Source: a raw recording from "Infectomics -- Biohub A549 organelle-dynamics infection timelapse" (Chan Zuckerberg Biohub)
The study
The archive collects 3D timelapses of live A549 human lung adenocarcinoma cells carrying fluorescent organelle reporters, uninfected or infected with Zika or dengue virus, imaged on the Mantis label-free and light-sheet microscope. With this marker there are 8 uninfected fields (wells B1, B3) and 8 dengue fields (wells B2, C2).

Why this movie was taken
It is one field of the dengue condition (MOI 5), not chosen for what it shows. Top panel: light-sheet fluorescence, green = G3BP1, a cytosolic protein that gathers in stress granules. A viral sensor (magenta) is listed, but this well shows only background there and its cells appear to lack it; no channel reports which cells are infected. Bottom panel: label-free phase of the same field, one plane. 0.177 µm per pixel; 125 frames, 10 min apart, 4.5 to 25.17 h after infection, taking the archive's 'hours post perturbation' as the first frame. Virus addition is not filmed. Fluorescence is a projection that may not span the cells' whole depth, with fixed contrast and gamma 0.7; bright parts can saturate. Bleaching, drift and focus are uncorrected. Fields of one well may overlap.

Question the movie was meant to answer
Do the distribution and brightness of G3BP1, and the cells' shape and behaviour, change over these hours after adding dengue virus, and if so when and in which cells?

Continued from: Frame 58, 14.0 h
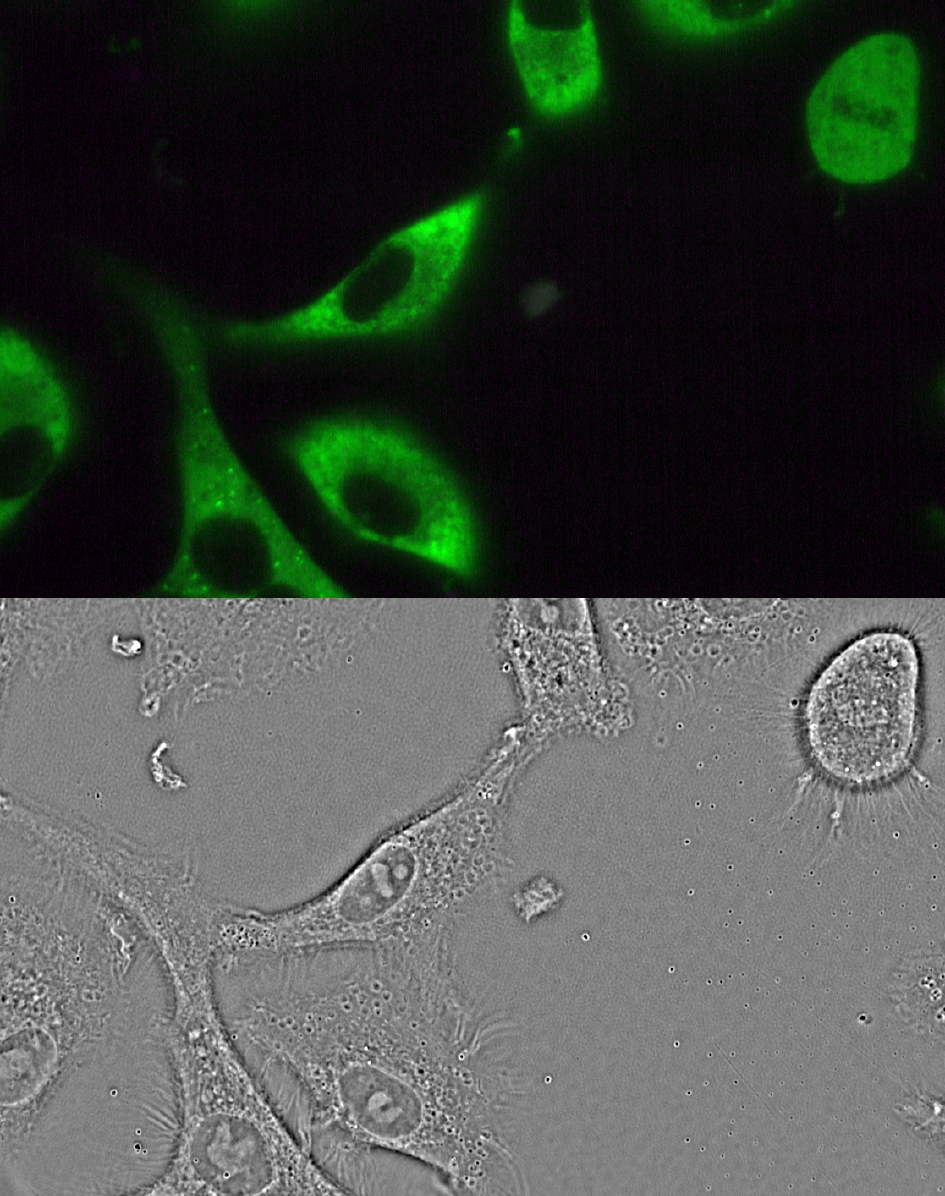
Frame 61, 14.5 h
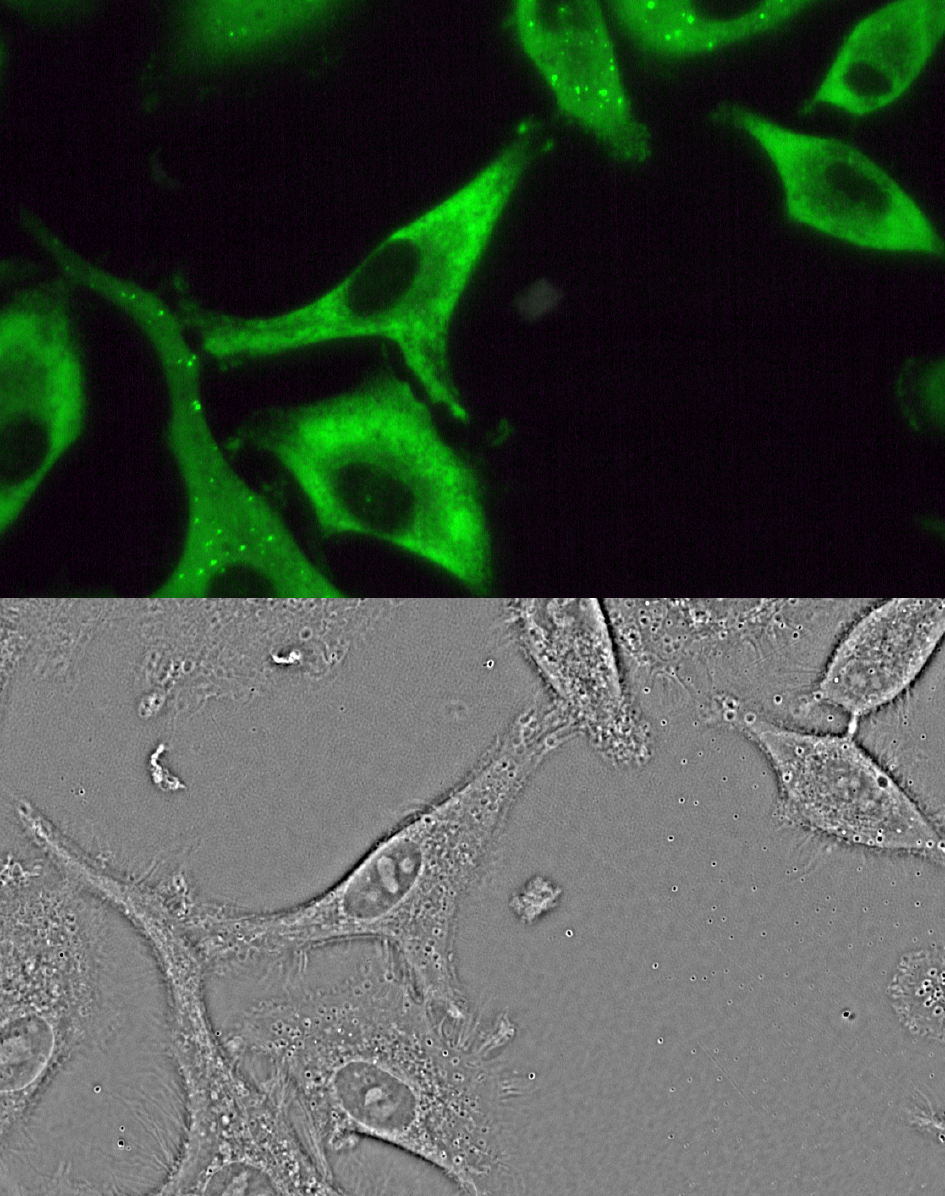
G3BP1 is now condensed into puncta in four cells, the strongest stress-granule evidence so far. In the compact cell at the upper edge, nearly smooth at 14.0 and 14.2 h, bright spots appear by 14.3 h and multiply by 14.5 h. The upper binucleate cell beside it holds several, the flat cell beyond it shows its own again, and the lower binucleate cell carries them through its body and along its process. Thin edges sharpen at 14.5 h, so focus helps reveal them. Yet the compact cell's spots precede that shift, and the two older daughters lack such puncta in the same frame, so cells probably differ in translational stress. Most G3BP1 stays diffuse, and infection remains unproven.

The mitotic cell has divided: by 14.2 h it is two blebbing cells joined at a furrow. Nuclear shadows return by 14.3 h as envelopes probably re-form, and by 14.5 h both are elongating, linked by a probable midbody bridge and without clear puncta. The upper older daughter narrows its flank lamella into a G3BP1-filled process.

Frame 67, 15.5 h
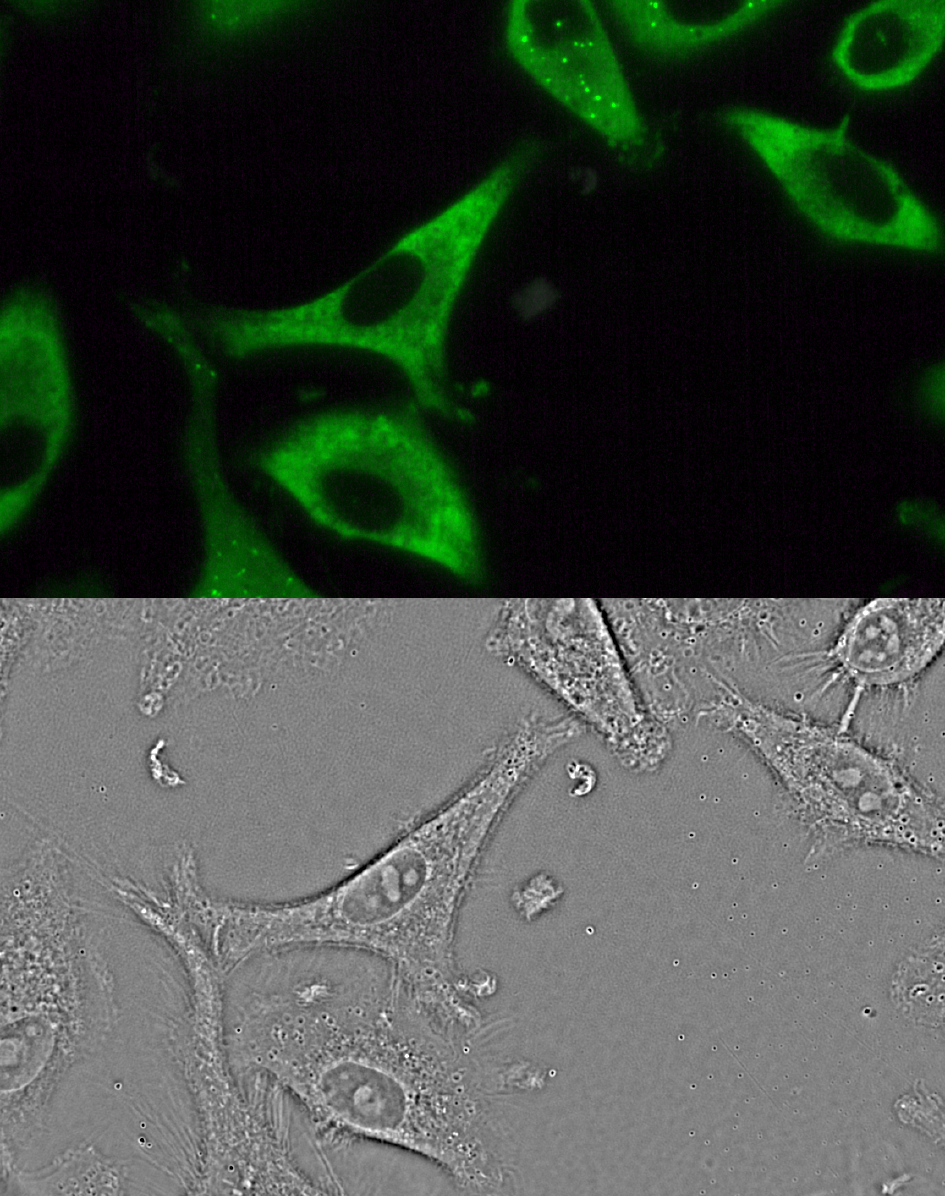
The puncta-bearing cells hold a mild, steady condensation through this hour rather than building a full stress response. The compact cell at the upper edge keeps roughly 10 to 18 discrete G3BP1 puncta throughout, the upper binucleate cell beside it keeps its own, and the lower binucleate cell carries smaller ones, yet they neither enlarge clearly nor drain the diffuse pool. Local or weak translation arrest could do this. So could strong repression with granule assembly held back: in other work dengue represses host translation while blunting even drug-induced stress granules (PMC5225315). Both older daughters stay free of clear puncta.

The lower binucleate cell is moving out of view: its nuclei leave the field, and its process shortens, most visibly by 15.5 h, leaving retraction fibres. Puncta are still visible in the part that remains, so fewer in view need not mean dissolution.

The newest daughters remain joined, their bridge lengthening and thinning as they separate, so abscission is probably incomplete. Nucleoli are clear in both by 15.5 h, and neither shows granules. G3BP1-containing ruffles flare at the compact cell's tip and the upper older daughter's contact with it by 15.0 h, then collapse without breaking that contact.

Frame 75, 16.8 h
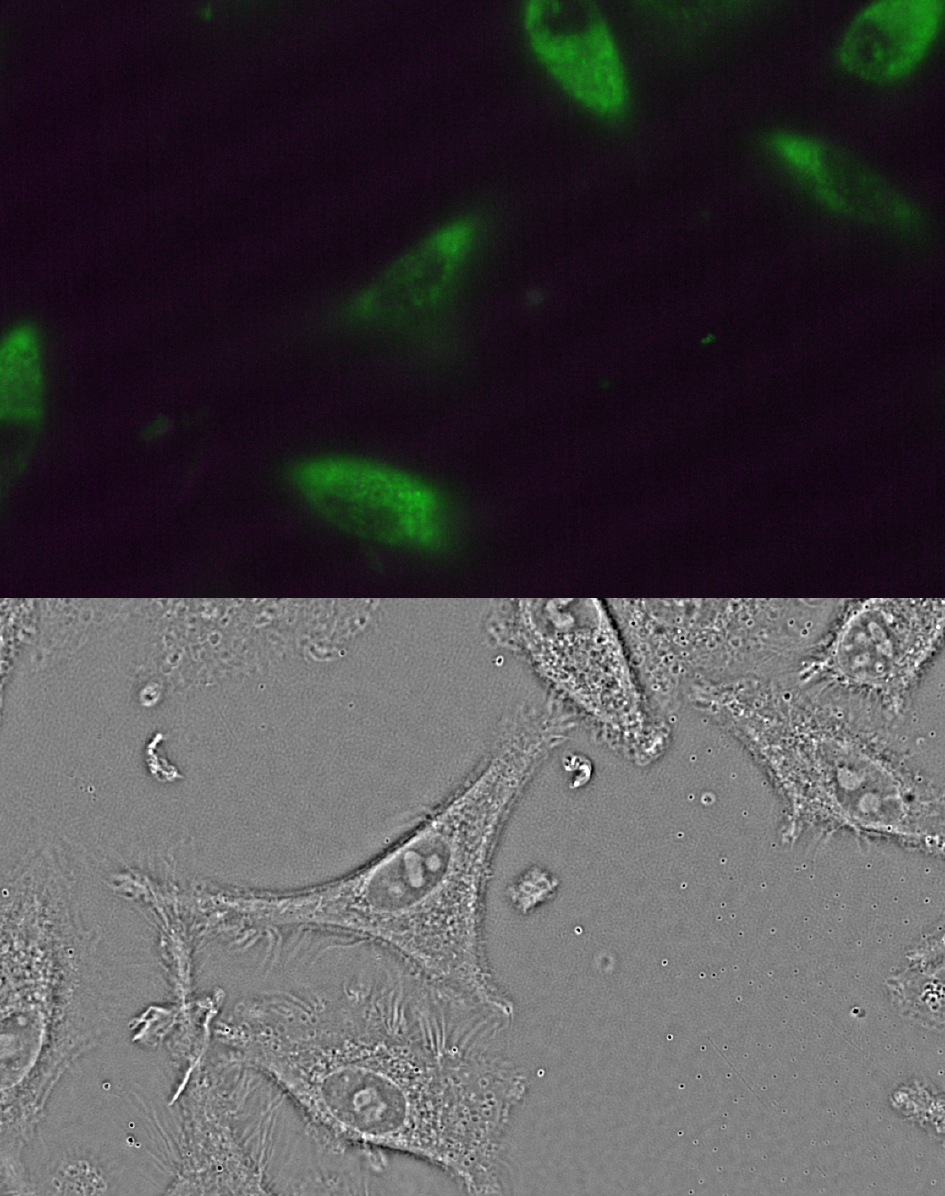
The lower older daughter has now joined the cells that condense G3BP1. Its cytoplasm is nearly smooth at 15.7 h, but ten minutes later many small puncta, about two dozen, surround its nucleus. They are strongest at 15.8 to 16.2 h and thin out by 16.7 h. At 14.5 h, with thin edges in view, this cell had none, so new small stress granules are plausible. Its sister stays largely smooth, so shared ancestry and surroundings did not synchronise them; they may differ in viral load or in eIF2α-kinase activity, but no marker here tests that. Much G3BP1 stays diffuse, though that alone does not show how far translation has fallen. The compact cell's puncta also fade from 16.5 h.

At 16.8 h G3BP1 dims and its puncta and sharp nuclear shadows vanish in nearly every cell, while phase shows intact, still-spread cells; a focus shift explains this better than dissolution or loss of protein.

The newest daughters have probably completed abscission: their bridge is no longer visible by 16.0 h, and the upper one's radiating fibres have shortened.

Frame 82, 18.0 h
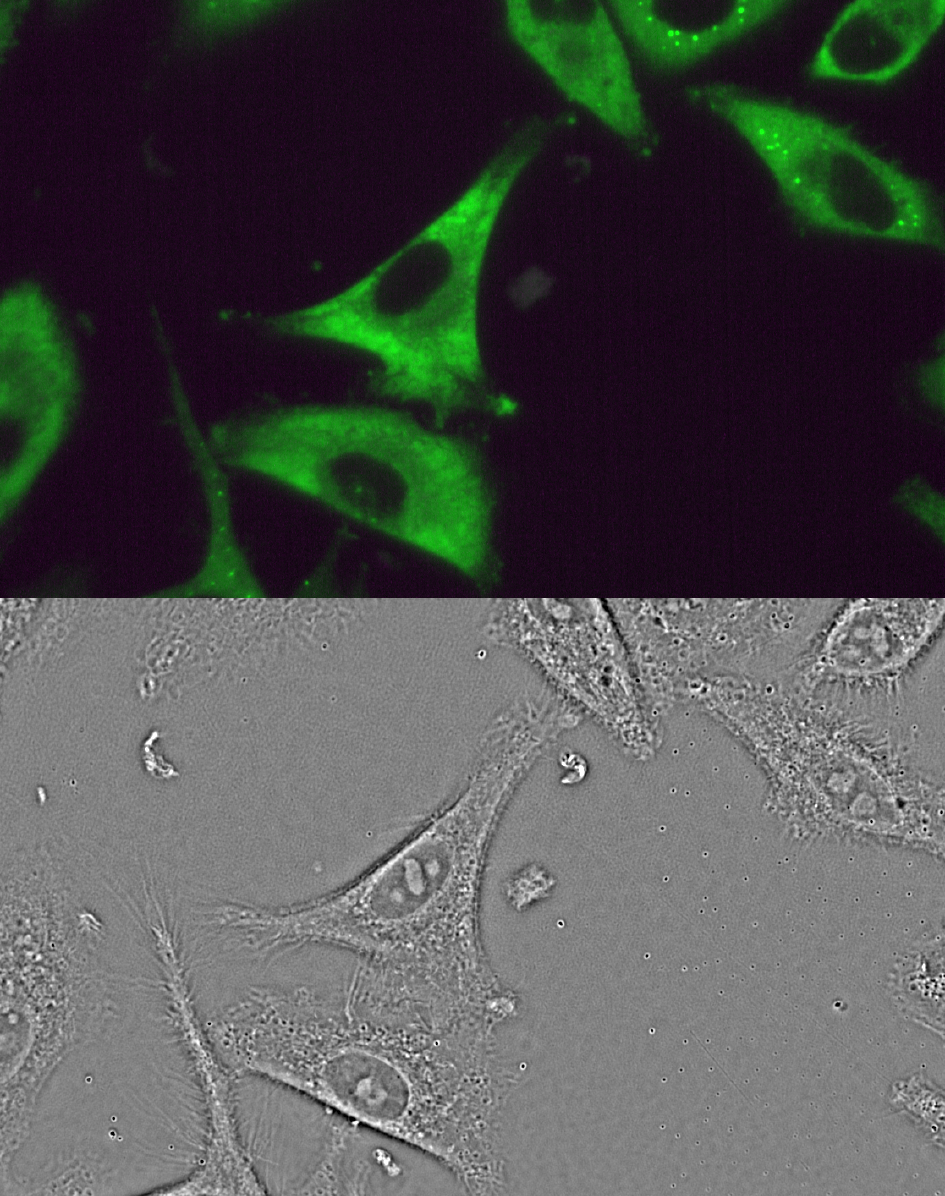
G3BP1 condensation is changing differently from cell to cell. The lower older daughter's many perinuclear puncta give way to a fine mottle at 17.0 h and a nearly smooth cytoplasm from 17.5 h, even at 18.0 h with thin edges in view. The compact cell also loses its puncta, and is nearly smooth from 17.3 h although its margins are sharp. Granules in both probably dissolved, though some could lie outside the imaged depth. The elongated cell beside the open space, apparently the lower newest daughter, shows puncta at 17.7 h and more at 18.0 h, while its sister stays smooth; sharper focus may contribute. The upper binucleate cell keeps bright puncta throughout, and those in the lower binucleate cell's returning process suggest that it had kept them while largely out of view. G3BP1 and nuclear shadows recover everywhere by 17.0 h, supporting the focus explanation.

The upper older daughter's tail separates from that process by 17.5 h and recoils, leaving retraction fibres. By 18.0 h it pushes a G3BP1-containing ruffled lamella toward its sister, as though protrusion has moved to that flank.

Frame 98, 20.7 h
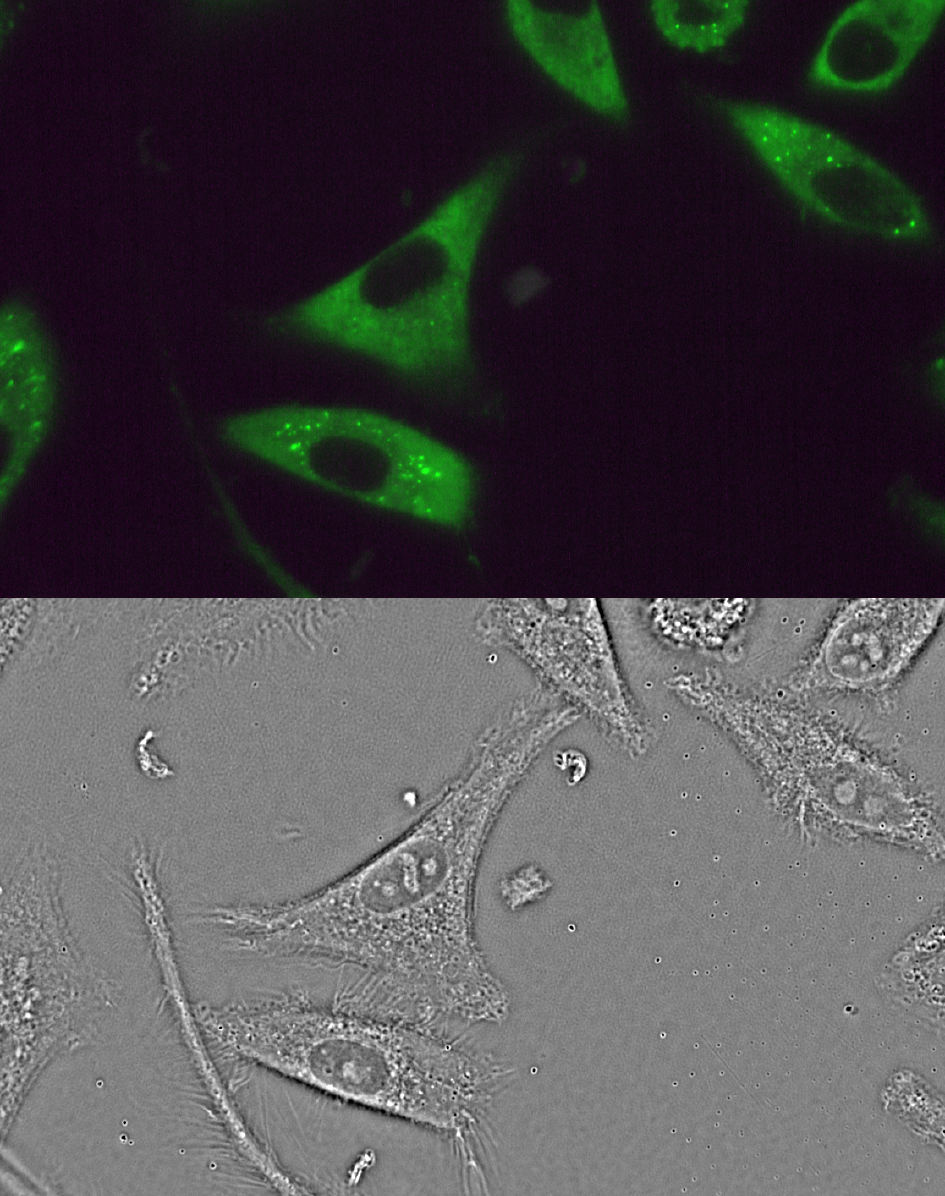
G3BP1 condensation now looks episodic. The upper older daughter, smooth at 18.0 h, holds some thirty puncta ten minutes later; they thin out over the next two hours and are scarcely visible by 20.7 h. Its sister stays smooth until 19.8 h, then forms a second set from 20.0 h, which is brighter and clustered on both sides of the nucleus by 20.7 h. Opposite changes in neighbouring cells argue against focus alone. In interferon-treated, hepatitis C-infected cells, GADD34 counters eIF2α phosphorylation and stress granules come and go (PMC4996823), and a few sporadically oscillating granules were reported in dengue-infected Huh7 cells (PMC5225315). Something similar is possible here, though infection remains unproven.

The large cell at the left edge gains puncta from 19.7 h, while the elongated cell beside the open space nearly loses its own, then regains them from 20.3 h. The upper binucleate cell, still spread at 19.7 h, contracts within ten minutes into a rounded, refractile body that retains puncta and leaves retraction fibres; dying or detaching is possible, as is mitosis. The lower binucleate cell's process thins to a strand, and the lower older daughter narrows, leaving retraction fibres.

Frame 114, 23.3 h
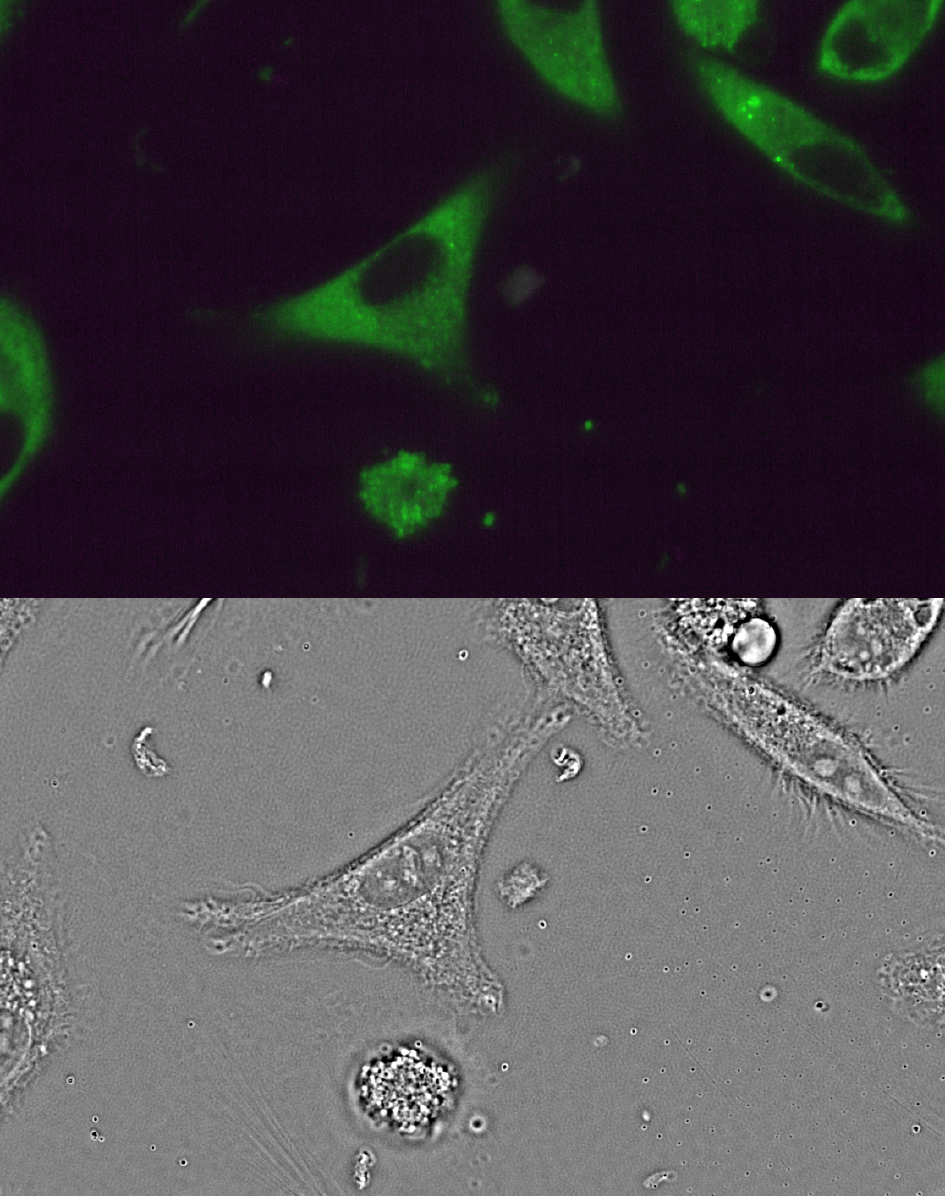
Two cells collapse within half an hour of each other, probably by apoptosis. The lower older daughter is still spread, with bright G3BP1 puncta around its nucleus, at 21.7 h; by 21.8 h it has detached its margins and is blebbing all over, probably from caspase-activated actomyosin contraction. Puncta are still visible in its core then. By 23.3 h it is a smaller, granular, refractile body without a nuclear shadow, with G3BP1-containing fragments nearby. It neither forms a metaphase plate nor divides, unlike the earlier mitotic cells. Retained G3BP1 argues against gross membrane rupture. The flat cell at the upper edge, thinly spread at 22.0 h, likewise pulls into a blebbing mass by 22.2 h and recoils out of view, leaving only strands; its fate cannot be followed.

The rounded upper binucleate cell now looks more likely dying than mitotic: from 22.0 h it carries a large, clear blister with little G3BP1, probably fluid-filled.

Dengue can trigger apoptosis in other work, but infection is untested here. Puncta do not commit cells to death: the left-edge cell loses its own by about 22.5 h and survives, and the elongated cell keeps a few, larger ones. The smooth sister stays spread. The lower binucleate cell's process withdraws, leaving retraction fibres.

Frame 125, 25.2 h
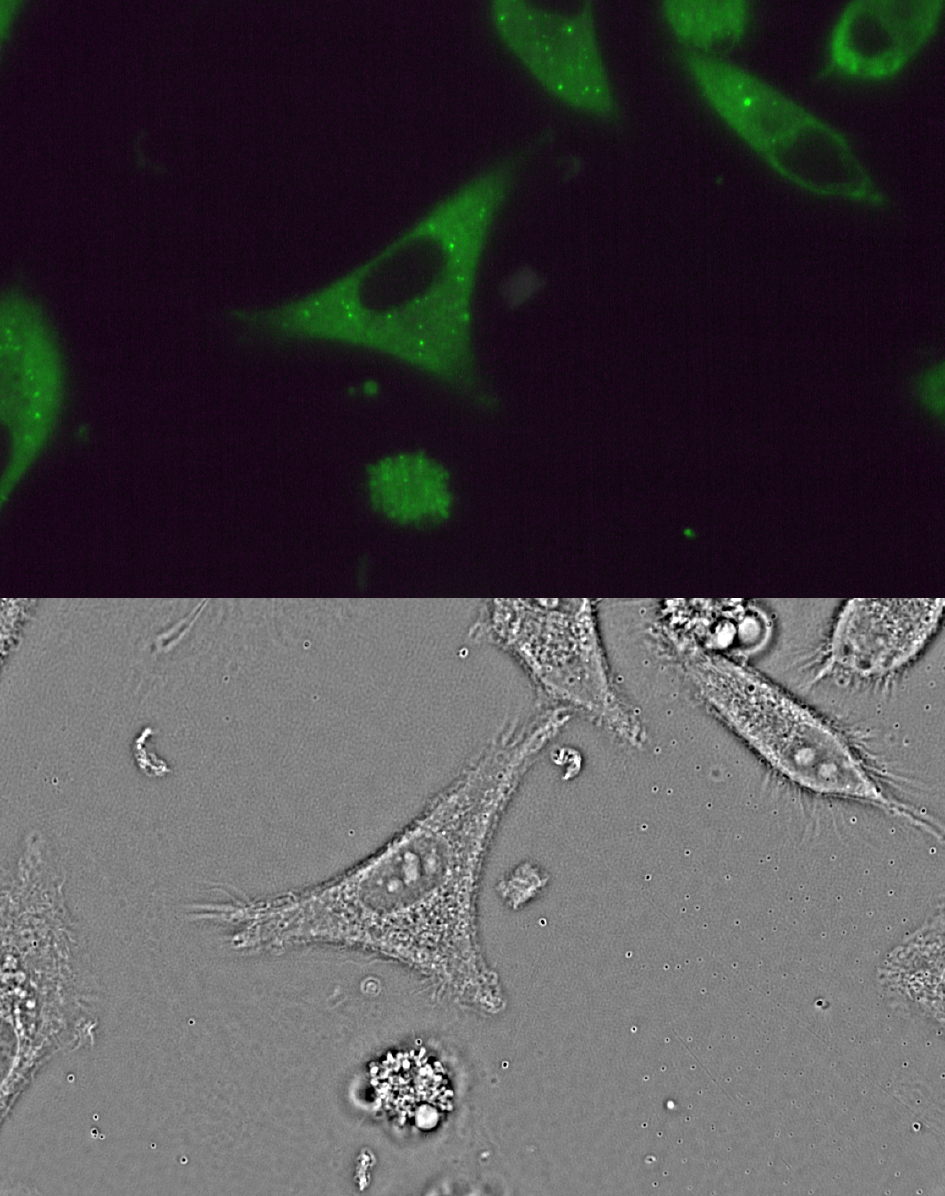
The surviving older daughter has entered a second round of G3BP1 condensation, which strengthens the episodic reading. Its cytoplasm, only finely mottled at 23.3 h, holds distinct puncta by 23.7 h, most around 24.2 h, and somewhat fewer by 25.2 h. Most G3BP1 stays diffuse, the cell remains spread and its nucleoli stay clear, so this is a mild, survivable response rather than a collapse. The compact cell it touches above also starts a second round, with puncta clear by 24.2 h and persisting to the end, and the left-edge cell regains its own by 24.3 h. The elongated cell keeps one large focus.

Its dying sister never respreads, which supports apoptosis. It stays compact and retains G3BP1, so its membrane has probably not ruptured grossly, but its puncta give way to coarse texture and a clear blister appears by 24.5 h. G3BP1-containing bodies nearby, most numerous at 24.0 to 24.2 h, may be apoptotic fragments, some perhaps drifting in from elsewhere. The upper binucleate cell's large blister gives way to several smaller ones. Whether dengue drives any of this remains untested here.

